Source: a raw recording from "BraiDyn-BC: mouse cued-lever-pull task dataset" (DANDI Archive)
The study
25 mice were trained over 15 sessions to pull a lever after a tone for water, while the whole dorsal cortex was imaged through the intact skull. The collection asks how cortex-wide activity relates to movement and to behavioural change during learning; mice were also imaged at rest.

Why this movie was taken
It is a one-minute excerpt of an awake resting recording before the first training day, not chosen for its content. Head-fixed female VGluT1-Cre::Ai162 mouse, 152 days old; no tones or rewards, lever free. GCaMP6s in excitatory neurons reports population calcium, not single cells. Left: blue-excited fluorescence, fixed contrast. Right: blue minus violet dF/F (violet is the calcium-insensitive reference), against each pixel's 25th percentile in the clip, -5.9% (black) to +26.8% (white); some blood-flow signal remains on vessels. Olfactory bulbs top, visual cortex bottom, left hemisphere left. 199 frames, 0-59.4 s, about 0.3 s apart, each averaging 9 raw frames, so faster events are blurred; no scale. Lever pulls: 0-5.2, 14.3-19.7, 25.0-26.5, 36.8-44.7, 58.0-59.4 s (intermittent within these spans). Load-sensor movement at least the session average: 0-6, 14-20, 24-28, 36-46, 58 s to end (2 s bins). No licks detected.

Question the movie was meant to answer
How does activity across the dorsal cortex vary at rest, where, and does it relate to spontaneous movement or lever pulls?

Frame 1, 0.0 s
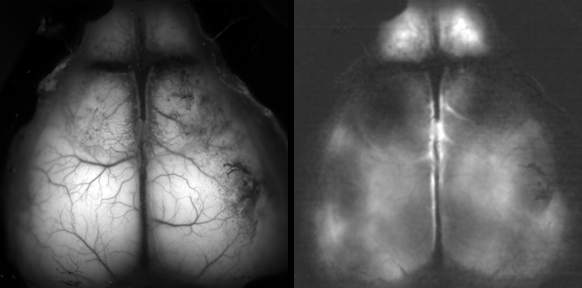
The dorsal cortex of an awake mouse lies under intact skull, with the olfactory bulbs in front, then frontal motor areas, somatosensory cortex, and retrosplenial and visual cortex behind. Excitatory neurons here carry GCaMP6s, which brightens as spiking raises their calcium, so each patch sums many cell bodies and much neuropil, weighted to upper layers. Callosal axons, shared thalamic input and brainstem arousal systems normally link the hemispheres, and in other mice spontaneous movement engages much of this sheet. The recording asks whether that holds before any training, with no tone or reward to drive activity.

The clip opens during a lever-pulling, moving bout, and the cortex is already active but unevenly so. Both olfactory bulbs are far above baseline, possibly from sniffing, which was not measured. Central cortex, probably limb and trunk somatosensory areas, is moderately raised on both sides, as are posterolateral patches, perhaps near auditory or lateral visual cortex. Anterolateral frontal cortex sits near baseline, and medial posterior cortex is only slightly raised. This near-mirror pattern fits coupled hemispheres. The brightest midline strips follow the sagittal sinus and its tributaries, so they probably include uncorrected blood-volume change. One frame cannot show whether movement drives the pattern; the coming pauses will test that.

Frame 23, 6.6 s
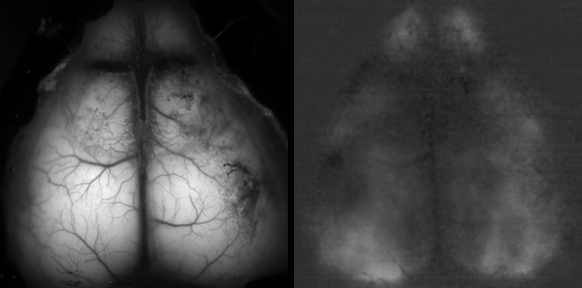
Central cortex, probably the limb and trunk somatosensory areas, is strongly engaged during the pulling bout and then falls quiet within about a second of its end. Both sides strengthen by 1.2 s, peak near 22% at 3.0-3.3 s and are still raised at 5.4 s, but lie near baseline by 6.6 s, after pulls ceased at 5.2 s. Touch and proprioceptive feedback, plus movement-linked arousal, probably sustained this firing; once it dropped, calcium clearance and GCaMP6s unbinding would give a decay of about this speed. The olfactory bulbs fall in the same step, perhaps as sniffing slows.

Posterior cortex, probably visual, follows its own course: it sinks steadily while pulling continues, with paired lateral spots below baseline at 2.1-2.7 s, then jumps about threefold within one frame at 3.0 s on both sides. A fresh arousal or visual drive could do this. After the last pull left visual cortex rises once more, peaking at 5.7 s as the right falls, and both stay moderately active through the pause. Anterolateral cortex even rises slightly, so quiet is not uniform. The midline vessel signal more than halves by 4.5 s, while central cortex is still bright, supporting a separate, non-neuronal origin. One offset cannot separate pulling from general movement.

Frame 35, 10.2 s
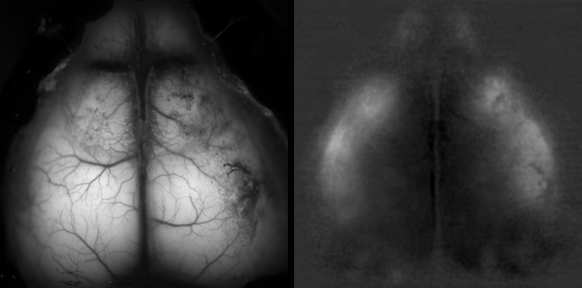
Lateral cortex switches on strongly in both hemispheres while the mouse is not pulling and load-sensor movement is below average, so activity here does not require lever or gross body movement. Paired anterolateral frontal patches strengthen faintly by 7.8 s, joined by weak posterolateral patches at 8.4 s. By 9.0 s a curved lateral band rises sharply; it then extends backward, and by 10.2 s its frontal end is fading while its posterior part holds or strengthens.

By position, the band probably covers mouth-related motor cortex and face and whisker somatosensory cortex, areas linked by reciprocal projections and across the callosum. Chewing, whisking or other facial movement could drive it without registering on the load sensor; internally generated activity is equally possible, since the face was not measured.

Meanwhile probable visual cortex loses its lingering activity by 9.0 s, the olfactory bulbs keep fading, and medial cortex sinks below its low baseline. The cortex has therefore switched networks rather than simply gone quiet; reduced input, active inhibition or residual blood signal could contribute to the medial drop.

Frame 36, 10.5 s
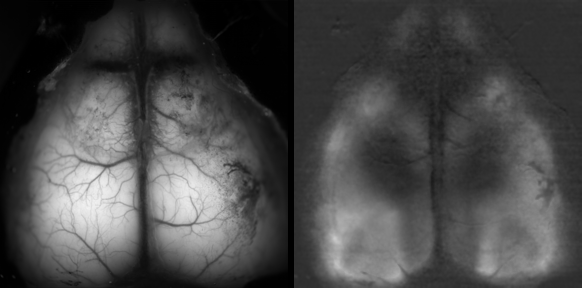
Visual cortex switches on abruptly in both hemispheres while the frontal part of the face-related band declines, so activity is now weighted toward the back of the cortex. Within 0.3 s both posterolateral fields rise from just below baseline to about 10%. The left has a straight medial border, probably the edge of primary visual cortex against retrosplenial and medial association areas. The posterior and lateral rims are brightest, perhaps higher visual or adjoining temporal areas. Medial cortex rises more weakly, while probable limb and trunk cortex stays low, so recruitment is selective.

This is unlikely to be the lateral wave simply creeping backward, because most of the visual field rises within one frame. A bilateral drive fits better: a change in light or gaze, an arousal input, or a spontaneous thalamocortical event; none was measured. Pulling is absent and load-sensor movement is low. Vessel and skull outlines sharpen slightly, but blue-excited light rises by about 11% while the violet reference implied by the two panels barely changes, so motion or blood flow can add only a little.

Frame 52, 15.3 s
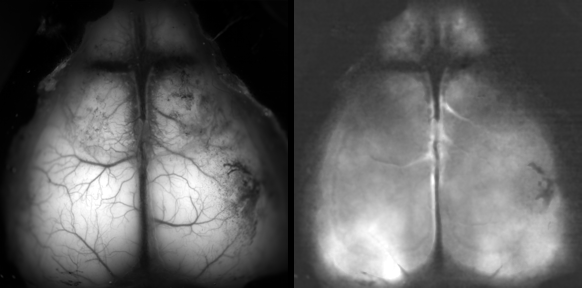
Cortex passes from a quiet state into its broadest activation so far as the mouse resumes moving and pulling. The visual event fades within about 0.6 s, first at the centre of each visual field, so it was a brief burst. Lateral cortex then sits below baseline until 13.8 s; the violet reference holds or rises slightly there, so withdrawn excitation or inhibition explains this better than blood inflow. At 13.2-13.8 s paired anterolateral frontal patches rise briefly before any pull, perhaps motor preparation or a small face movement.

Pulls restart at 14.3 s. The olfactory bulbs are rising by 14.1 s and strong by 14.4 s, with central and posterolateral cortex following; by 15.3 s the bulbs have eased while activity fills most of the sheet. Such breadth suggests movement-linked arousal, probably through neuromodulators and thalamus, added to limb feedback. Probable visual cortex responds most, especially on the left, so one shared drive is not enough; frontal cortex responds least.

This second bout supports the movement link but cannot show what drives it. The midline strips appear at 14.4 s, vanish at 14.7 s after the first pull and return from 15.0 s, too fast for blood volume alone, so brain motion probably adds.

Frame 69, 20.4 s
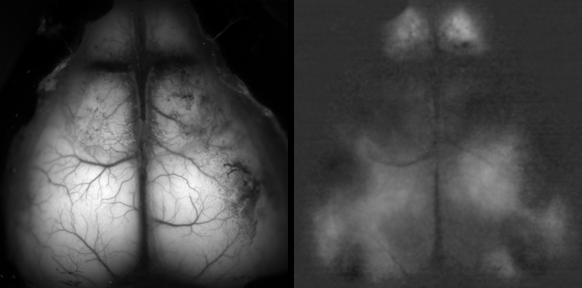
The cortex-wide onset burst gives way to a sustained movement pattern: probable limb and trunk somatosensory cortex and the posterolateral patches stay near their peak through the bout, while other areas fall back by different amounts. Visual cortex is already past its peak by 16.2 s and declines to the end of the bout, probable whisker cortex settles at about 10%, and anterolateral frontal cortex returns to baseline by 17.1 s. The core pattern is bilateral and resembles the first bout, so it is repeatable. A brief arousal drive at movement onset, followed by continuing touch and proprioceptive input, would explain these two phases. In running mice, limb motor cortex likewise stays depolarised through a bout while primary visual cortex responds mainly at onset (PMC5883328).

The olfactory bulbs follow a slower course, climbing to a plateau at about 17.1-18.6 s, possibly with sustained sniffing.

Pulls stop at 19.7 s, and by 20.4 s bulbs and central cortex have dropped sharply but remain raised, broadly as GCaMP6s decay would allow. The midline signal fades with them. During the bout blue-excited light over the sinus rises by up to about 40%, the opposite of what extra blood would do, and in-plane shifts are tiny, so vertical brain motion or a narrowed sinus fits better than dilation.

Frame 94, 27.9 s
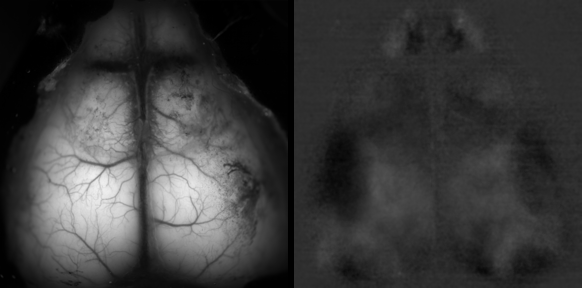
The cortex repeats its movement sequence in a short third bout: posterior sensory areas peak first, then probable limb and trunk somatosensory cortex. During the pause most of the sheet falls toward or below baseline by 22.8 s. The olfactory bulbs rebound at 21.3-21.6 s after central cortex has faded, so their activity is not tied to pulling; renewed sniffing is one possibility.

At 23.7-24.0 s the bulbs and medial cortex rise briefly, then the bulbs return almost to baseline by 24.6 s while medial posterior cortex stays slightly raised. This is a separate small event, perhaps a twitch, sniff or arousal fluctuation, and not a smooth ramp into the bout. Visual and medial posterior cortex rise steeply at 24.9 s, around the pull at 25.0 s. Probable visual cortex peaks at 25.2-25.5 s on both sides; by 26.7 s it has eased while central cortex peaks just after the last pull. This order repeats the second bout and fits an early arousal-linked drive followed by limb feedback.

By 27.9 s activity has collapsed, and lateral areas, probably face and whisker cortex, lie below baseline, most clearly on the left. The violet reference there is unchanged or slightly raised, so reduced excitation or inhibition is likelier than blood inflow.

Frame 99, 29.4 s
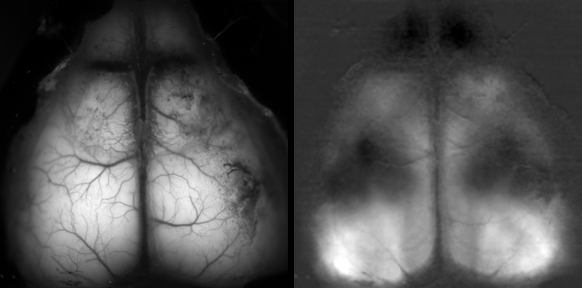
Visual cortex fires in two brief bilateral bursts about 1.2 s apart, after pulling has stopped and while load-sensor movement is below average. Both visual fields rise within one frame at 28.2 s, fade through 28.5 s, fall below baseline by 29.1 s, then surge slightly higher at 29.4 s. Medial cortex, probably retrosplenial, joins each burst at about half to two-thirds of the visual size, while the olfactory bulbs sink below baseline and probable whisker cortex drops between bursts. Anterolateral frontal patches climb steadily across both bursts, from near baseline at 27.9 s to about 7% at 29.4 s. They therefore follow a slower course of their own and do not alternate with visual cortex.

The match to the 10.5 s burst makes this a recurring pattern at rest. Synchronised thalamocortical volleys, with recurrent inhibition or withdrawn excitation between them, could produce it; repeated changes in light or gaze are alternatives. The sharp areal borders argue against a uniform optical artefact. The violet reference shows no matching spikes, so the bursts are not blood or motion signal. The half-fall of about 0.35 s is within the range of 0.36-0.51 s averages reported for visual neurons in GCaMP6s transgenic mice (PMC4177405), given their wide spread.

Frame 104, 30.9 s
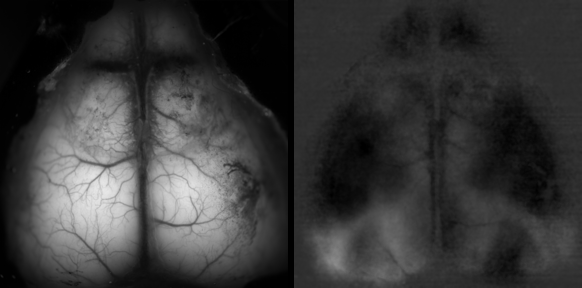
Visual cortex fires a third bilateral burst, so this is now a short rhythmic train, with peaks at 28.2, 29.4 and 30.3 s, while the mouse is not pulling and load-sensor movement stays low. As the second burst fades, anterolateral frontal cortex and an adjoining lateral strip, probably mouth-related, reach their own peak at 29.7-30.0 s while a more posterior lateral patch, probably whisker cortex, sinks below baseline. Visual cortex then surges within one frame, with the frontal patches still active, so the two networks overlap.

Recurrent thalamocortical excitation, ended each time by inhibition or adaptation, could produce this roughly one-per-second rhythm; repeated eye movements or changes in light remain possible. The third burst is stronger on the left, so the hemispheres share timing but not gain.

By 30.9 s the frontal and mouth-related activity has collapsed within 0.6 s, leaving lateral cortex dark on both sides. Visual cortex is in another trough, part of the right field below baseline, while the left posterolateral edge stays raised. The violet reference over visual cortex has drifted down by several percent without following single bursts, as slow blood inflow behind active tissue would produce.

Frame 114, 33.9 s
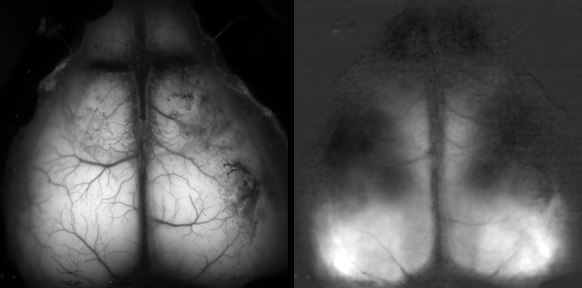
Visual cortex keeps firing in rhythmic bilateral bursts, at intervals of roughly 0.8-1 s. Both visual fields peak at 31.2, 31.8-32.1, 33.0 and 33.9 s. Between bursts they fall by different amounts: they stay above baseline at 31.5, 32.4 and 33.3 s, but drop to or below it at 33.6 s. The 31.2 s burst is stronger on the left, and the hemispheres become nearly equal by 33.0-33.9 s.

Medial cortex beside the midline, probably retrosplenial and medial motor-cingulate areas, brightens with each burst, most widely by 33.9 s. Reciprocal links with visual cortex and thalamus could recruit it; in other awake mice, faster 5-Hz oscillations are likewise shared by visual and retrosplenial cortex (PMC12894671). Lateral somatosensory cortex remains low, but it lifts in phase with most bursts, so it is not simply switched against visual cortex. The olfactory bulbs stay quiet.

With no pulling and low load-sensor movement, an internal thalamocortical rhythm is a reasonable guess, perhaps in a less alert state. Most bursts rise in one frame and fall over the next two or three, so a slow rhythm is resolved here, although averaging over 0.3 s hides any faster spiking inside each burst. The violet reference again lacks the bursts.

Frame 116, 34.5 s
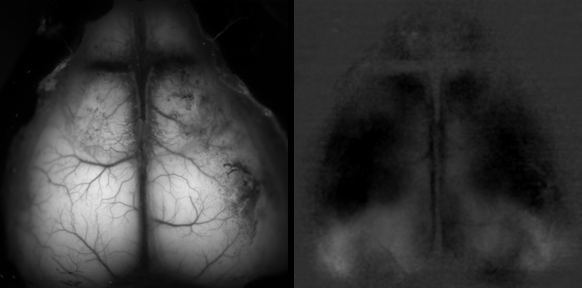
Visual cortex ends its burst together in both hemispheres, losing about half its excess signal by 34.2 s and most of it by 34.5 s. Only modest activity survives, strongest along the posterolateral rims, probably higher visual or adjoining temporal areas that also led earlier bursts. Medial cortex, recruited at the peak, falls with it to baseline or below, supporting a shared visual-medial circuit.

The trough reaches beyond that circuit: probable face, whisker and limb somatosensory cortex sinks further below baseline on both sides, and medial frontal cortex darkens. Reduced thalamocortical excitation, recurrent inhibition or a synchronised low-firing state could silence these areas together. The violet reference is nearly flat over lateral cortex, so blood inflow can explain little of its darkening. The olfactory bulbs stay just below baseline and rise slightly, so a uniform loss of light is unlikely.

The fall is also present in blue-excited light alone. A half-fall near 0.36 s is brisk but possible for GCaMP6s if firing stops together across the area, because reported averages in transgenic mice are 0.36-0.51 s (PMC4177405). Pulling is still absent and load-sensor movement low. Given the earlier troughs, this need not end the train.

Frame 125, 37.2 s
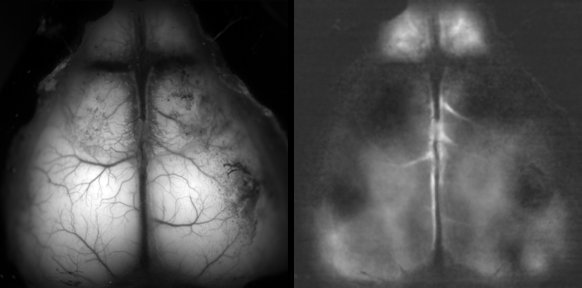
The visual cortex fires one more strong bilateral burst, then the cortex switches to its movement pattern as pulling resumes. After a deeper trough at 34.8 s, both visual fields rise to a peak at 35.4 s, the left about twice the right, with medial cortex joining. By 36.0 s they have collapsed to baseline or below, and no further burst appears before pulling. Movement-linked arousal may suppress the synchronised rhythm, although the train could have ended on its own.

At 36.3-36.6 s small central patches on both sides, clearer on the left and probably limb somatosensory or adjoining motor cortex, climb out of the trough to about baseline, and the olfactory bulbs begin to rise at 36.6 s. Pulls restart at 36.8 s, so this could reflect preparation, but body movement may already have begun. By 37.2 s the olfactory bulbs, limb and trunk cortex and posterolateral patches are active on both sides, while anterolateral frontal and probable whisker cortex lag. This fourth bout repeats the movement pattern. The midline vessel signal returns abruptly with it, again favouring some brain motion.

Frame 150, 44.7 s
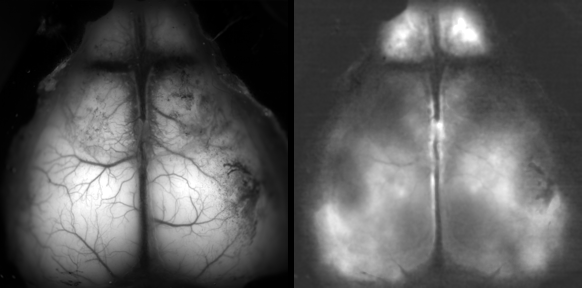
The cortex sustains its movement pattern through the longest bout so far, but the drive comes in waves. At 38.4 s posterior cortex falls near baseline and limb and trunk somatosensory cortex stays only weakly raised, probably a lull between intermittent pulls. By 39.6 s the limb and trunk areas are strong on both sides and remain so, which fits renewed touch and proprioceptive input. A small left-central focus stands out at 39.6 and 44.7 s, perhaps one body-part subfield.

Posterior cortex brightens broadly at 42.3 s, so its recruitment is not confined to bout onset, as I suggested; a fresh movement or arousal surge could drive it. By 44.7 s the posterolateral areas are very active and the frontal darkening has largely lifted, suggesting wider engagement.

The olfactory bulbs stay high even through the lull, so they do not follow limb input; sustained sniffing is possible. The midline signal vanishes in the lull while limb cortex stays raised, so motion or blood signal alone cannot explain the cortical activity.

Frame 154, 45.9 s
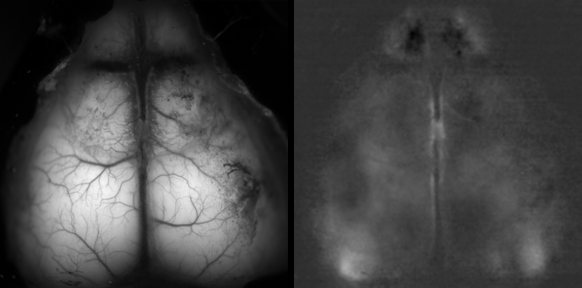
The cortex shuts down its movement pattern after the last pull at 44.7 s. Limb and trunk somatosensory cortex fades smoothly on both sides from 45.0 s and is only about 5% above baseline by 45.9 s. This gradual decline, halving in about 0.7 s, fits falling limb feedback and arousal followed by calcium clearance and GCaMP6s unbinding. It is slower than the 34.2 s visual collapse, which suggests that firing tails off here but stopped abruptly there.

The posterolateral patches shrink to a small focus at the back of each hemisphere, probably lateral higher visual or adjoining temporal cortex. These foci outlast limb activity, suggesting a separate drive.

The olfactory bulbs stay high until 45.3 s, then plunge, their medial cores passing below baseline by 45.9 s. Slowed sniffing and granule-cell inhibition of mitral and tufted cells could contribute, but such a fall is fast for GCaMP6s, so blood or motion signal may add. The midline signal halves at 45.0 s but then persists without pulling, so it does not simply track pulls; the coarse load-sensor bin still registers movement.

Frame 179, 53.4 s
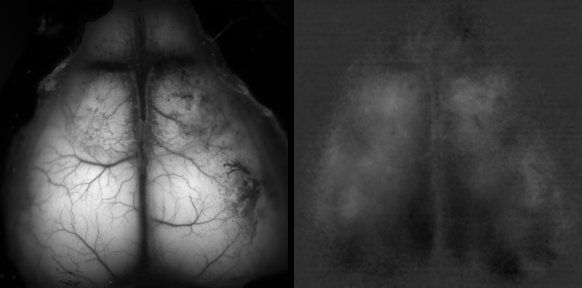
Lateral face-related cortex takes over while the mouse is neither pulling nor moving much on the load sensor, so the 9.0 s pattern was not a one-off. The left posterolateral focus fades by 47.1 s and the right soon after, but right visual cortex then flares alone from 48.0 to 49.5 s, peaking at 48.6 s, showing that visual areas can act on one side. Anterolateral frontal cortex is already raised by 46.2-46.5 s on both sides; with the strips behind it, probably mouth motor and orofacial somatosensory cortex, it peaks at 49.2 s. Chewing or grooming-like face movement, or internal activity, could drive it.

The frontal activity comes in bilateral pulses, with later crests near 51.0, 52.2 and 53.1 s. From 51.6 s it becomes more diffuse, reaching much of left somatosensory cortex by 52.2 s, perhaps through local and corticocortical connections. A small right central spot, probably a limb subfield, is active alone at 49.2-50.4 s. Meanwhile medial posterior and visual cortex sink below baseline, with no bilateral burst; quiet alone therefore does not guarantee the visual rhythm. The midline signal fades over several seconds without pulling, so here slow recovery of blood volume fits better than brain motion.

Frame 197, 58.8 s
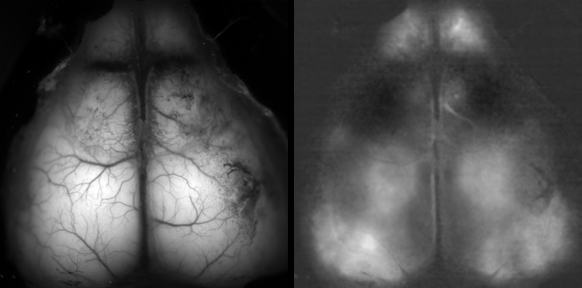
The cortex passes through its quietest stretch, then re-enters its movement pattern for a fifth time, with limb cortex leading. The face-related activity collapses by 54.3 s to small paired lateral foci, probably whisker or adjoining somatosensory cortex. From 55.2 to 57.0 s little remains beyond a faint left strip, posterolateral areas lie below baseline, and no visual burst appears.

At 57.6 s, before the first pull at 58.0 s, probable limb cortex rises on both sides from a focus that is clearly stronger on the left, with weaker posterolateral patches, while the olfactory bulbs and frontal cortex barely change. Left-sided limb activity would suit preparation or an early movement of the right forelimb, which works the lever in this mouse's task sessions; the limb used here was not recorded. By 57.9 s the bulbs and posterior areas have joined. The right limb area catches up by 58.5-58.8 s, as left visual cortex surges and anterolateral frontal cortex darkens.

Limb cortex leads visual cortex at this onset, so the posterior-first order I described at 27.9 s is not fixed. The midline vessel signal stays low until 58.5 s, well after the cortex is active, so it cannot be the source of this cortical rise.

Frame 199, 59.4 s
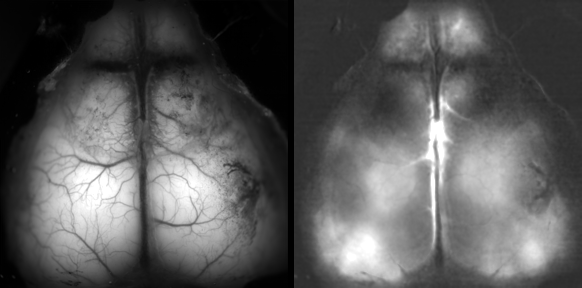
The cortex strengthens its fifth movement response: as pulling continues, limb and visual activity climb together and begin to reach the frontal areas. Limb and trunk somatosensory cortex rises from about 13% to 19% on both sides, while a compact posterolateral focus intensifies on the left by 59.1 s and a near-mirror one emerges on the right. These are probably visual subfields sharing an arousal or gaze-related drive. Anterolateral frontal darkening lifts to about baseline, medial frontal cortex brightens, and the olfactory bulbs remain raised.

The midline vessels brighten steadily from 58.8 to 59.4 s, on both sides and into side branches, after cortex is already active. Blue-excited light over the sinus rises by up to about 40%; vessel dilation would darken it, and in-plane shifts are tiny. Vertical brain motion or emptying of the sinus during effort therefore fits better than added blood.

Across the minute, movement bouts repeatedly engage bulbs, limb and posterior cortex, whereas stillness hosts face-area activity or visual bursts. Rest is therefore not one cortical state, though this single clip shows association, not cause.

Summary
Excitatory cortical neurons, linked by callosal and corticocortical axons and shared thalamic and arousal input, moved between at least three largely bilateral patterns.

- Movement pattern: The pulling bouts (from 0, 14.3, 25.0, 36.8 and 58.0 s) engaged the olfactory bulbs, probable limb and trunk somatosensory cortex and posterolateral cortex, with anterolateral frontal cortex usually low. At 15.3 s activity briefly filled most of the sheet. Arousal plus limb feedback probably drove this. Limb cortex fell to a fraction of its level within about a second of the bouts ending at 5.2 and 44.7 s. At 57.6 s left-weighted limb activity preceded the first pull.
- Face-related pattern: During stillness, lateral, probably orofacial and whisker, cortex rose at 8.7-10.5 s and, in pulses, at 46.2-53.4 s, peaking at 49.2 s; its frontal part also rose at 28.2-30.3 s.
- Visual pattern: Visual cortex burst at 10.5 s, then repeatedly from 28.2 to 35.4 s, roughly once per second, while lateral somatosensory cortex was mostly low. A thalamocortical rhythm is my best guess. The train was last seen just before pulling resumed.

From 55.2 to 57.0 s most cortex was quiet. Midline vessels brightened with pulling in blue-excited light itself, so vertical brain motion or a narrowed sinus fits better than dilation.

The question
The movie answers this partly. Resting activity clearly varies by region and over seconds, and the movement pattern recurs in all five bouts, receding in the pauses. In 2 s bins, limb and bulb signals follow the load sensor closely (r about 0.93), visual cortex less (0.58) and anterolateral frontal cortex not (-0.34). Strong activity also occurs without pulling and with low load-sensor movement: visual bursts (10.5, 28.2-35.4 s) and lateral activity (9.0, 49.2 s). Activity is therefore related to movement but not explained by it alone.

Pulling cannot be separated from body movement, because the two nearly coincide and the load sensor is binned at 2 s. Face, eyes and sniffing were not measured. One mouse and one minute show association, not cause.

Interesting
1. Rhythmic visual bursts in stillness. They could mark a less alert thalamocortical state, or repeated eye movements or light changes. I am confident they are real blue-excited signal, because the violet reference lacks them. This mouse shows similar one-frame visual rises in a later task session; another resting mouse showed only three and no train. Visual and retrosplenial cortex share faster 5-Hz bouts in other awake mice (PMC12894671). Abnormal events in some GCaMP6 lines are typically absent from visual cortex (PMC5604087), so they are a less likely cause. Test with the raw frames, pupil video in darkness, and visual cortex and thalamic electrodes.

2. Lateral somatosensory cortex drops below baseline during the visual train (30.9-36.6 s). It still lifts in phase with many bursts, so this looks like a lowered background and not strict alternation; inhibition or withdrawn excitation could cause it. I am fairly sure of the pattern. Blood inflow is unlikely to explain most of it, since the violet reference there changes little. Test with recordings from inhibitory neurons and brief silencing of visual cortex.

3. Olfactory bulbs partly uncouple from limb cortex. The two usually rise and fall together (r 0.92), but the bulbs rebound at 21.3-21.6 s and stay high through the 38.4 s lull, perhaps with sniffing. I am fairly sure of the dissociation and unsure of its cause. Test with a nasal thermistor and naris block.

